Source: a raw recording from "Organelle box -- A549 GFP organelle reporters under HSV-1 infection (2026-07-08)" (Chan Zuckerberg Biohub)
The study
Live A549 human lung adenocarcinoma cells, each well carrying one GFP-tagged organelle marker, are left uninfected or given mCherry-tagged herpes simplex virus 1 (HSV-1) at MOI 3 and imaged on a spinning-disk confocal.

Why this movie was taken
It is one field of many in a collection pairing organelle reporters with infected and uninfected wells; nobody chose it for what it shows. For this marker there are 32 infected fields (wells B2, C2) and 18 uninfected fields (A2, D2); fields of one well may overlap. This field received virus. Top left: GFP-TOMM20 (mitochondrial outer membrane), a maximum projection that may not span the cells' whole depth. Top right: label-free phase, reconstructed from brightfield, one plane. Bottom left: the virus's mCherry, which fills infected cells, one plane. Bottom right: Hoechst (DNA), one plane. There are 7 frames, at 0, 3, 6, 9, 12, 15 and 18 h after virus was added; cells can move, divide or detach unseen between them. 0.351 µm per pixel. Fluorescence is shown with gamma 0.7 and fixed contrast; the brightest parts can saturate. Bleaching, drift and focus are uncorrected.

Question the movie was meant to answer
Do mitochondria, cell shape, nuclei and the viral mCherry signal change over 18 h after virus is added, and if so how and when?

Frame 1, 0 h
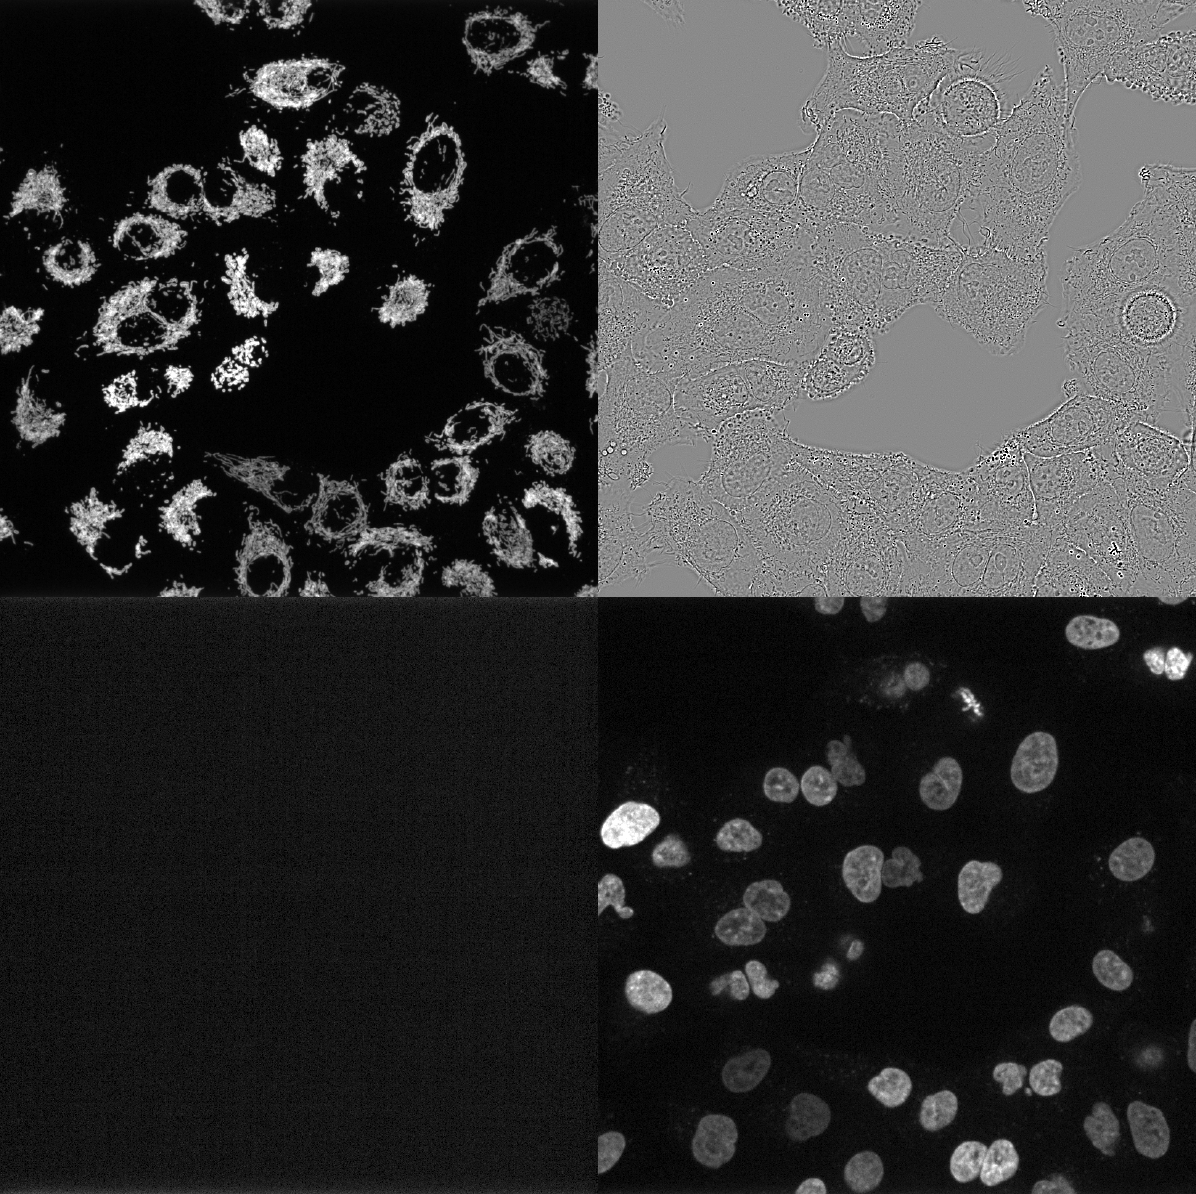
These A549 lung epithelial cells are a growing, still-open sheet, and at 0 h they show no sign of viral gene expression. GFP-TOMM20, part of the import complex on the mitochondrial outer membrane, outlines mitochondria as threads and short rods packed around each nucleus, sparse toward the thin cell margins. This arrangement normally reflects a balance of fission, fusion and transport along microtubules. The cells differ from the start: some have loose filamentous networks, while a few small cells beside the central gap hold bright, clumped, rounded mitochondria, probably from prior stress, so fragmentation alone cannot later be credited to virus.

Most cells are flat and in contact, and most nuclei are in interphase with textured chromatin, although several are lobed, as is common in tumour lines. One rounded cell has its chromosomes on a metaphase plate and dim, dispersed mitochondria, so division is continuing. A second rounded cell is probably also mitotic, but its DNA is out of the imaged plane.

HSV-1 is known to deliver its genome to the nucleus, express genes in a cascade and replicate DNA there. The absent mCherry means that reporter has not accumulated, not that virus has failed to enter. The experiment asks how organelles, shape and nuclei follow its appearance.

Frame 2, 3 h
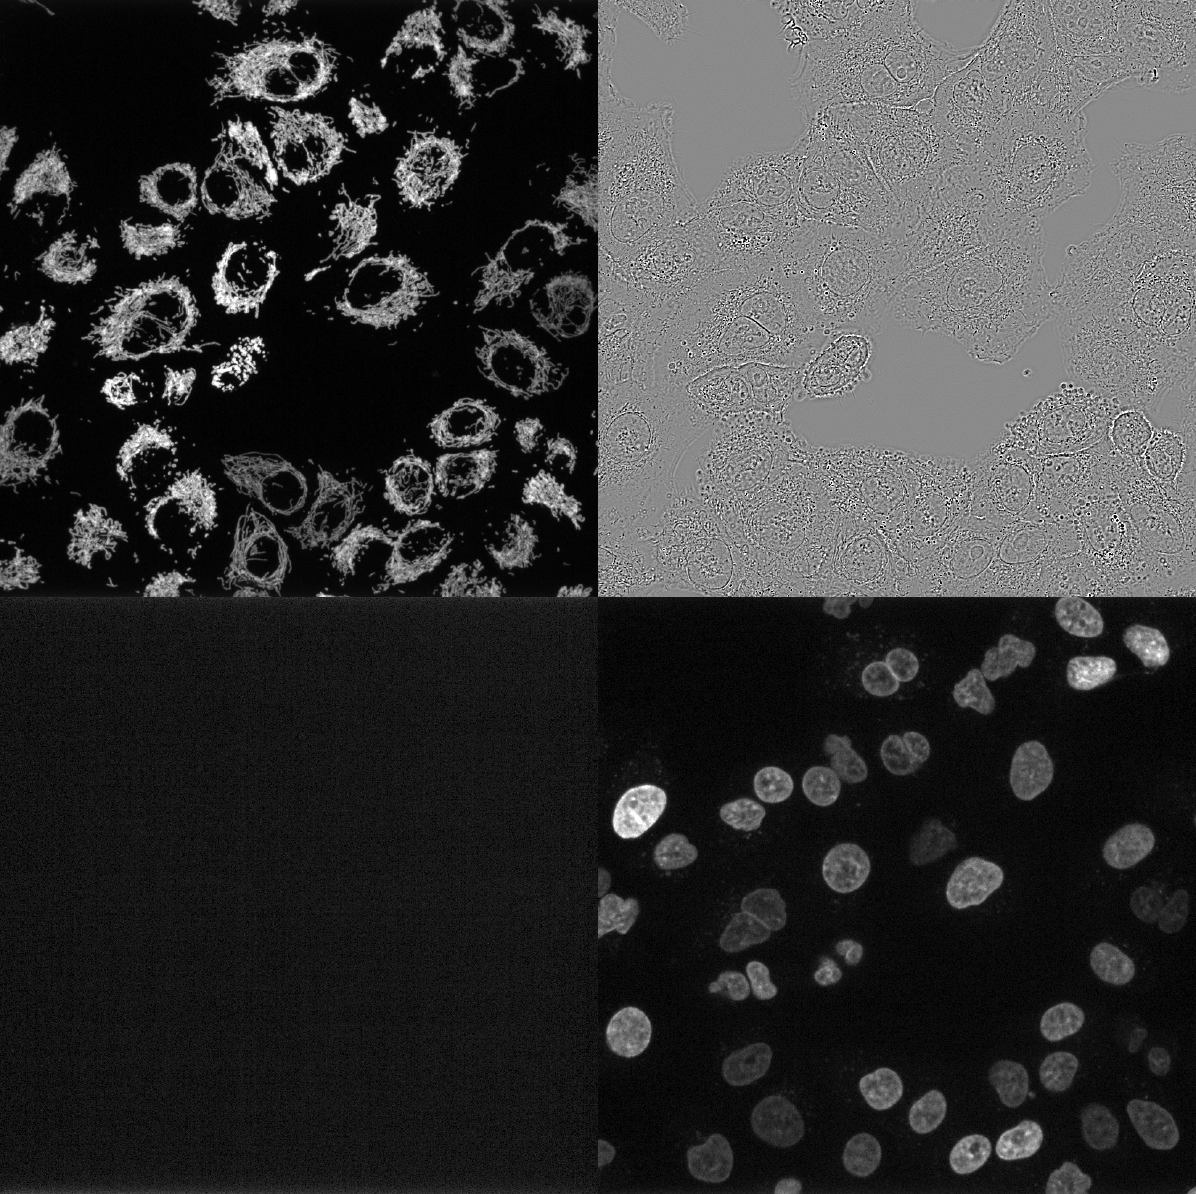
The mitochondria have shifted toward fusion: across most of the sheet, the short, clumped rods seen at 0 h are now longer TOMM20-labelled tubules, looping around nuclei and running into the cytoplasm. Free mitochondrial ends per length of network fell by about a tenth. Two of the small stressed-looking cells beside the gap now hold threads, so their fragmentation was at least partly reversible, while their neighbour remains punctate. Recovery from handling should lengthen mitochondria in uninfected wells too, but three uninfected fields show no consistent fall in free ends over these hours, whereas two other infected fields do. An early response to virus, or to the inoculum, is therefore more likely than recovery alone.

Division has continued. The metaphase plate of 0 h is gone. The second rounded cell has flattened and now shows two dim nuclei within a mitochondrial ring, supporting mitosis, though separation into two cells is unclear. Near it, two small, adjoining rounded cells with faint nuclei are probably new daughters.

Viral mCherry remains undetectable, and interphase nuclei keep their textured chromatin. In other work, HSV-1 early genes are already active by 3 h, so infection may be under way below this reporter's detection.

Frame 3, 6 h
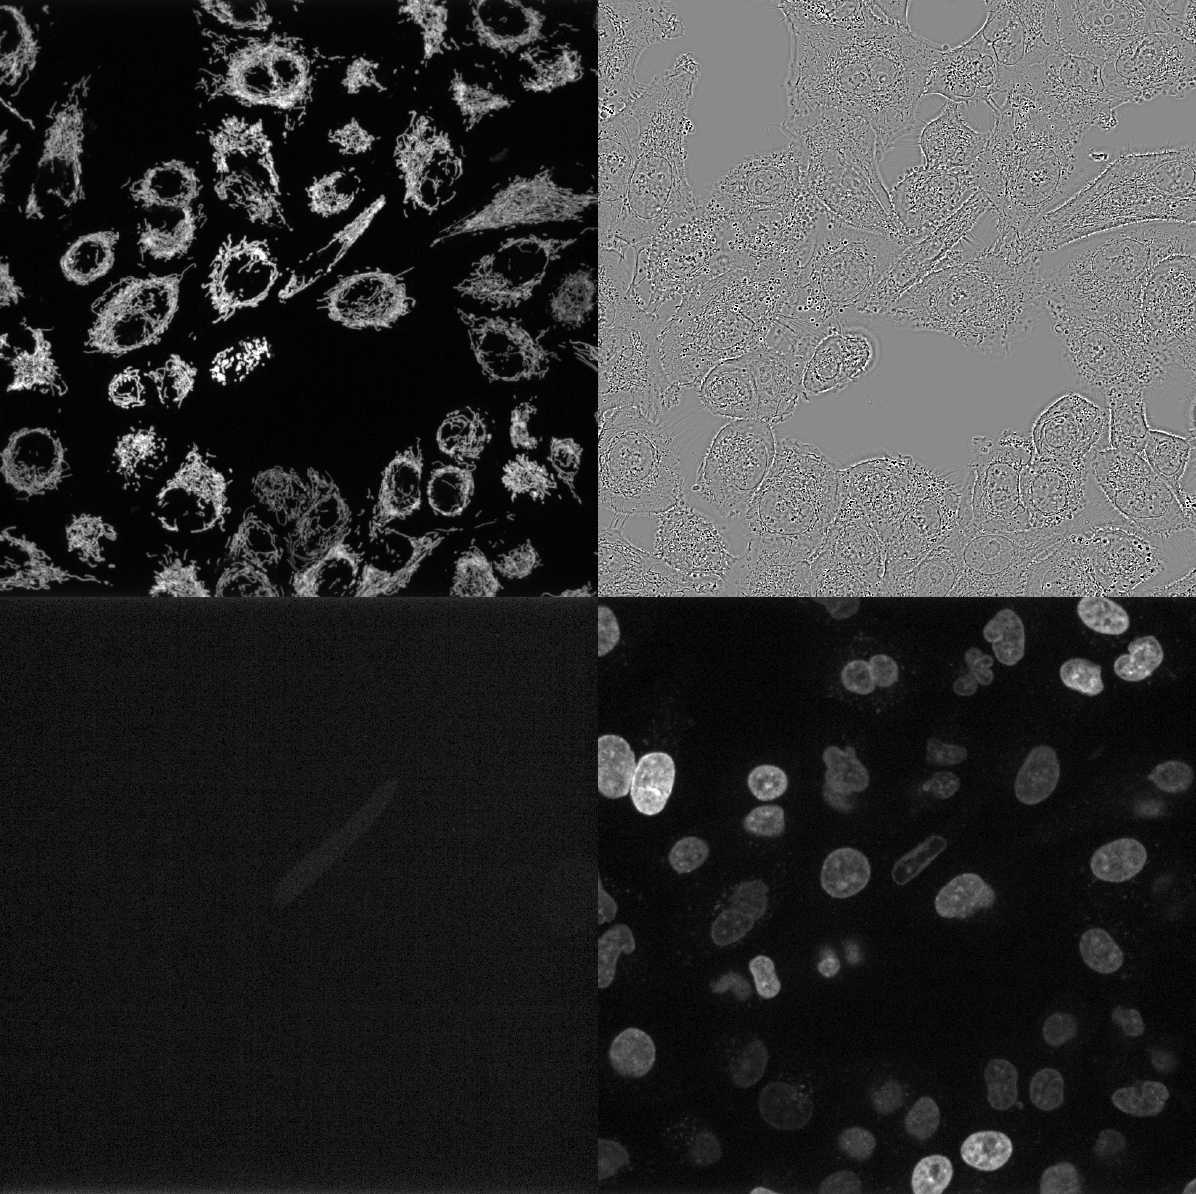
Viral gene expression has become detectable in two cells. A narrow, spindle-shaped cell near the middle of the sheet contains faint mCherry, and a rounded cell at the sheet's right side is fainter still; by position this is probably the cell that was dividing at 0 h, so recent mitosis did not prevent infection. In the spindle-shaped cell, Hoechst signal is drawn into a thin rim around an elongated nucleus with a dark interior. In other HSV-1 infections, growing viral replication compartments push host chromatin to the nuclear edge [PMC6832731], so this cell has probably entered viral DNA replication. It was probably broader at 3 h; its mitochondria now lie along its sides and toward its ends, still partly threadlike, so reporter onset here comes without wholesale fragmentation.

Elsewhere, cells are pulling in: several have narrowed or rounded, with thicker margins in phase and small gaps opening between neighbours. Uninfected fields instead keep spreading into their gaps, so weakened adhesion or raised contractility from infection below reporter detection is the likelier cause. Most mitochondria remain tubular, though one contracted cell beside the gap has become more punctate, and the persistently punctate cell has not recovered. Most other in-focus nuclei keep interphase texture, so infection is advancing unevenly.

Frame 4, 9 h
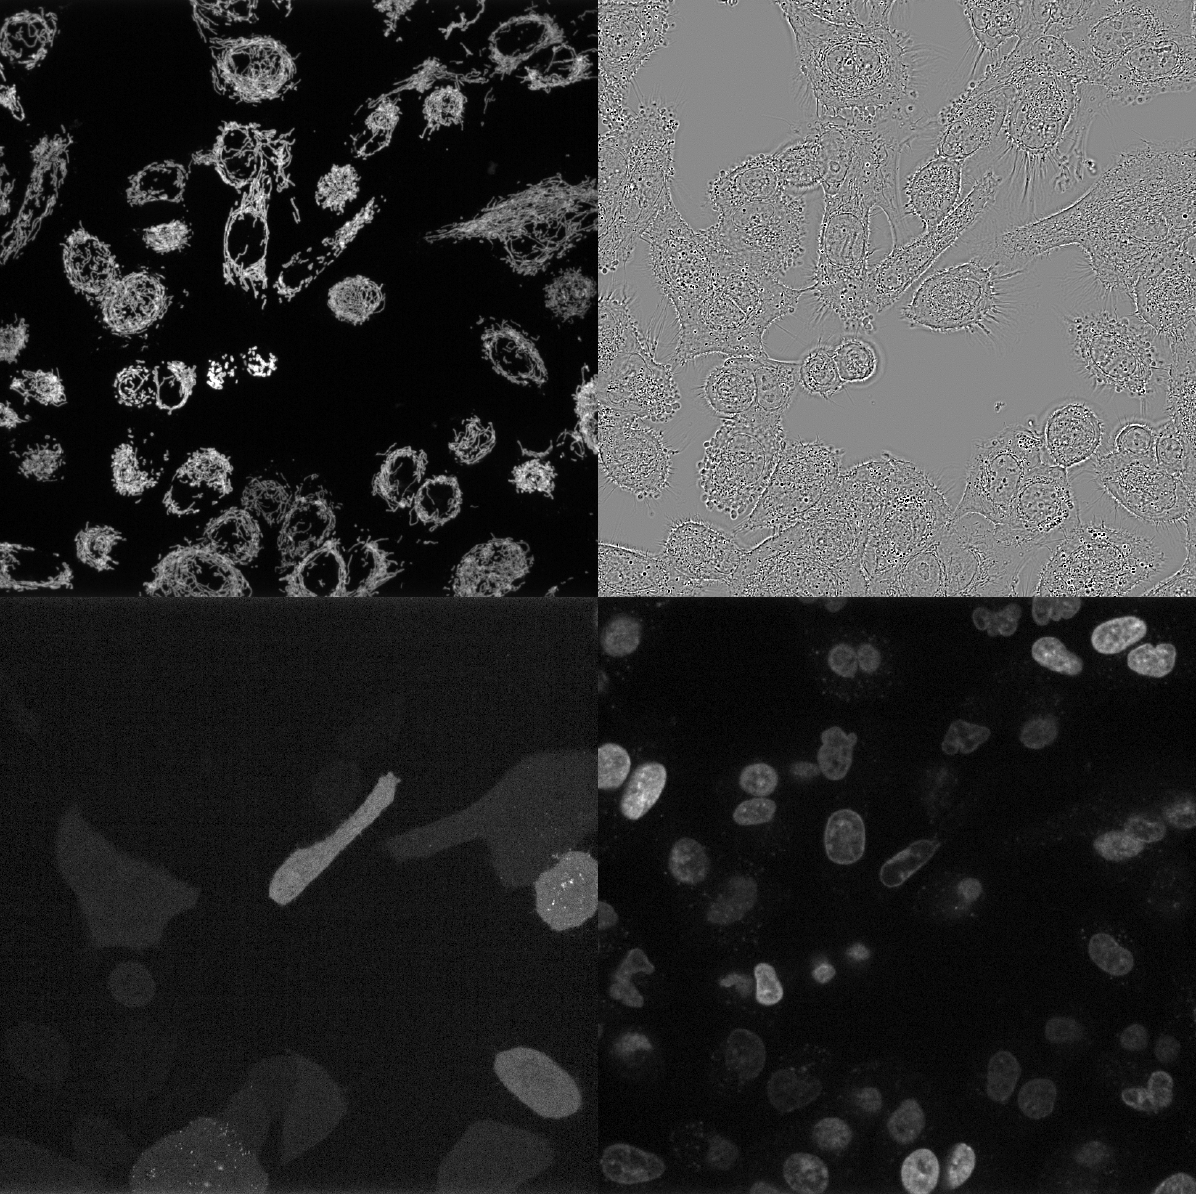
Viral expression has spread from two cells to about a quarter of the sheet between 6 and 9 h, but unevenly: mCherry is faint in several broad cells and strong in a few. Viral dose, timing of entry and the state of each cell could explain the range. The first positive cell has grown much brighter, its chromatin still rims the nucleus, and its mitochondria have broken into shorter rods. One of the paired small cells beside the gap is now faintly positive and more punctate, while its negative partner keeps tubules. Yet a large positive cell at the lower edge retains long, looping mitochondria. Across the sheet, mitochondria are at their most continuous so far, with about a fifth fewer free ends than at 0 h, so elongation still dominates.

Contraction has intensified. Cells have withdrawn toward their nuclei, leaving spiky retraction fibres and wider gaps, and their mitochondria are gathered into compact balls. Some lack detectable mCherry, as do several nuclei with chromatin-rich rims, so infection probably runs ahead of the reporter; uninfected fields show no such contraction at this time. The persistently punctate cell now appears as two rounded, mCherry-negative bodies. Two nuclei and an internal boundary were already present there, so these are probably adjoining cells rounding apart.

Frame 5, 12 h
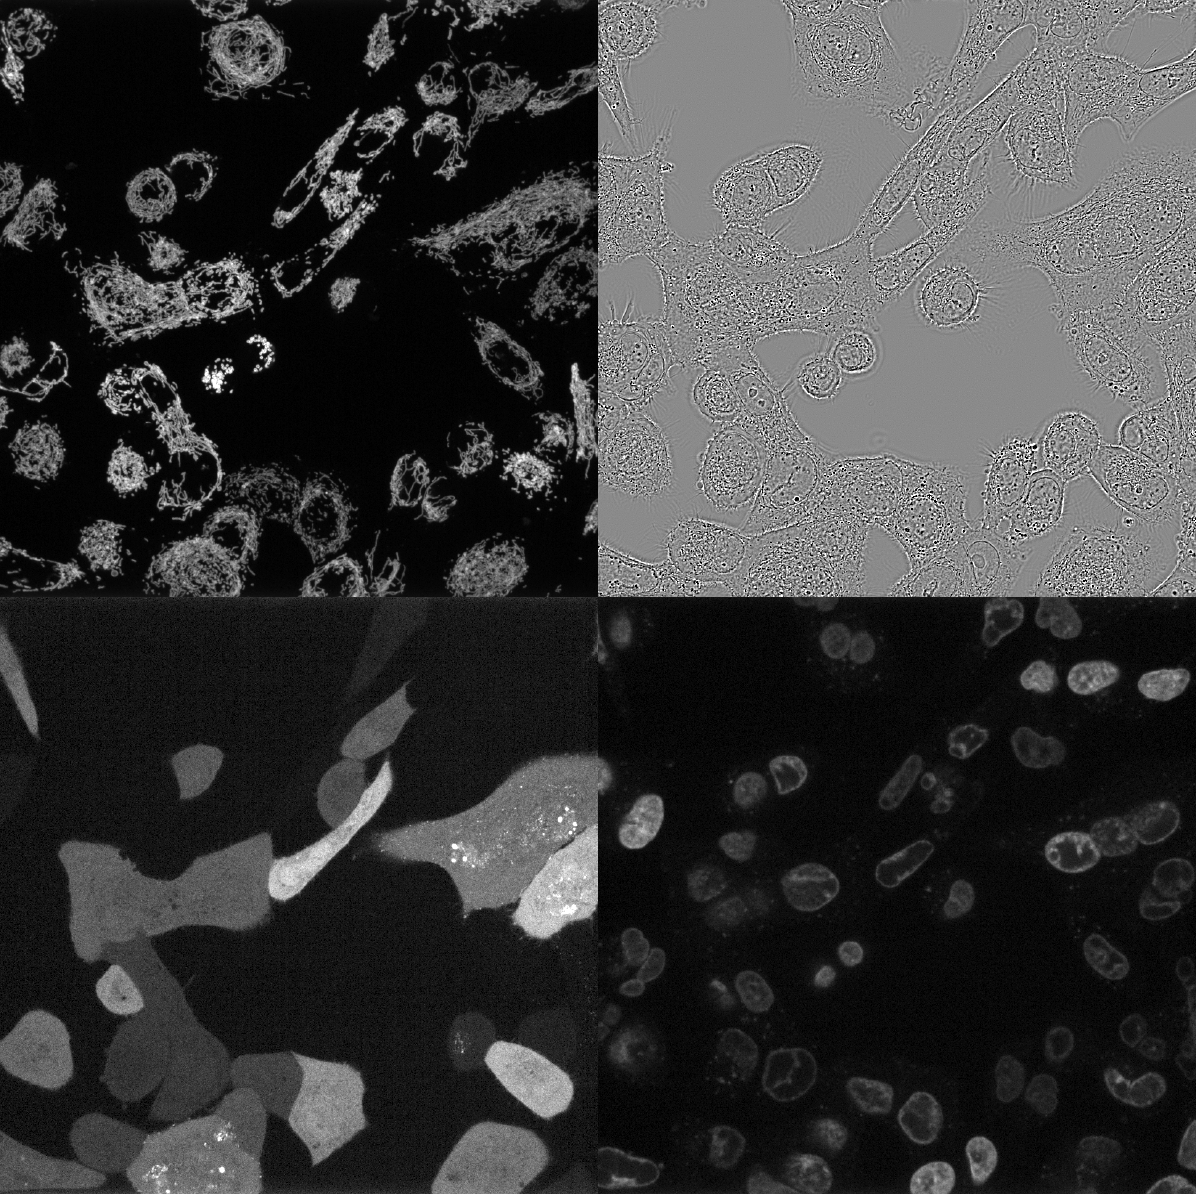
Viral expression now reaches about half of the cells, and those already positive at 9 h are brighter, including the first spindle-shaped cell and the large right-hand cell. Many more nuclei have dark interiors bounded by chromatin rims, sometimes with inward clumps, probably reflecting expanding viral replication compartments. Several upper cells remain mCherry-negative with bright, textured nuclei. In a few positive cells, mCherry puncta have multiplied or enlarged, perhaps because the acid-stable protein collects in lysosomes.

Infected cells have probably begun to fuse. The faintly positive broad cell of 9 h and an mCherry-negative neighbour now form one two-lobed body with at least three nuclei and the same mCherry level throughout. The negative partner of the small pair has likewise joined the cell below it, with mCherry even from one nucleus to the other, while adjoining cells keep sharp steps. Viral fusion proteins can do this, although wild-type HSV-1 rarely forms syncytia [PMC13556964].

Mitochondria have opened from rings into wider networks in these bodies, yet across the sheet free ends are rising again, mostly in brighter cells. The spiky cell beside the gap has rounded further without mCherry and lost over half its TOMM20 signal. One rounded positive cell contains several small DNA bodies, suggesting nuclear fragmentation or extreme lobing.

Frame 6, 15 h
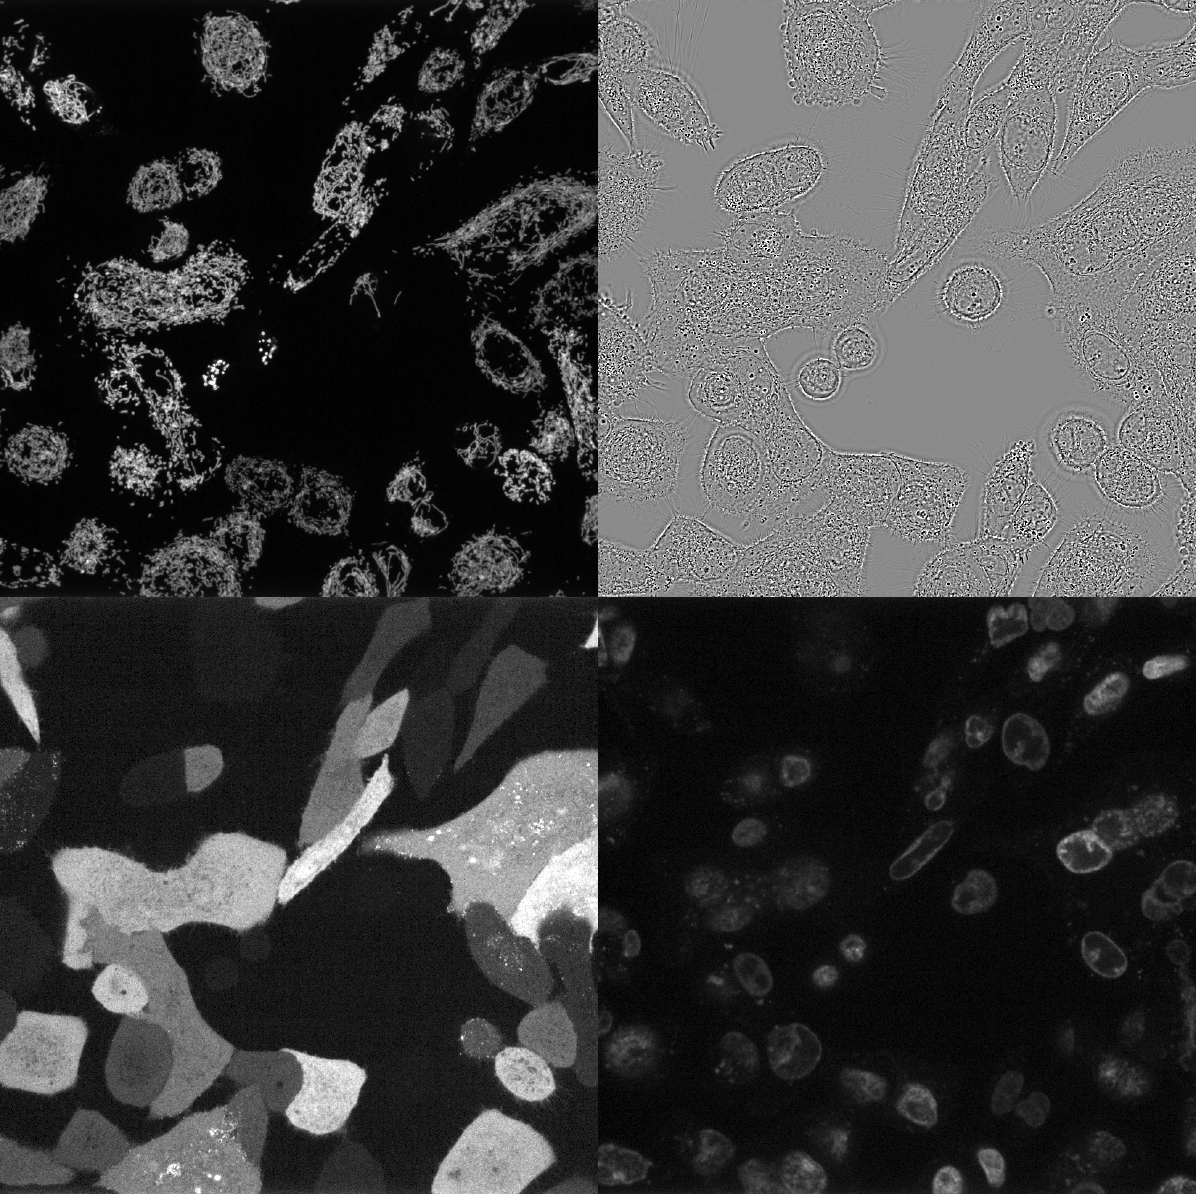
Viral expression has reached nearly the whole sheet: existing mCherry signals have strengthened, and several previously negative upper cells are now faintly positive but keep tubular mitochondria. The rounded, punctate pair beside the gap and the rounded cell in the gap also show a trace of mCherry, so poor viability did not fully exclude virus. Late entry, a slow expression cascade or spread from neighbours could explain the delay.

The two-lobed body keeps its spread while its mitochondria become shorter and merge into one population around several nuclei, as expected after cell fusion. Another merger is probable: the rounded cell with several DNA bodies and the nearly negative elongated cell beside it now share one outline, an even mCherry level and one dense mitochondrial mass, with both the small DNA bodies and a larger blurred nucleus inside. The small bodies therefore look like a multilobed nucleus, not a dying one.

Mitochondrial shortening is now widespread among mCherry-positive cells. Near the lower right, a strongly positive cell has rounded, its mitochondria have turned punctate, and mCherry-excluding holes have appeared, probably vacuoles. The rounded cell in the gap retains only a few radiating mitochondrial strands. Many nuclei are blurred by focus, limiting a reading of chromatin loss.

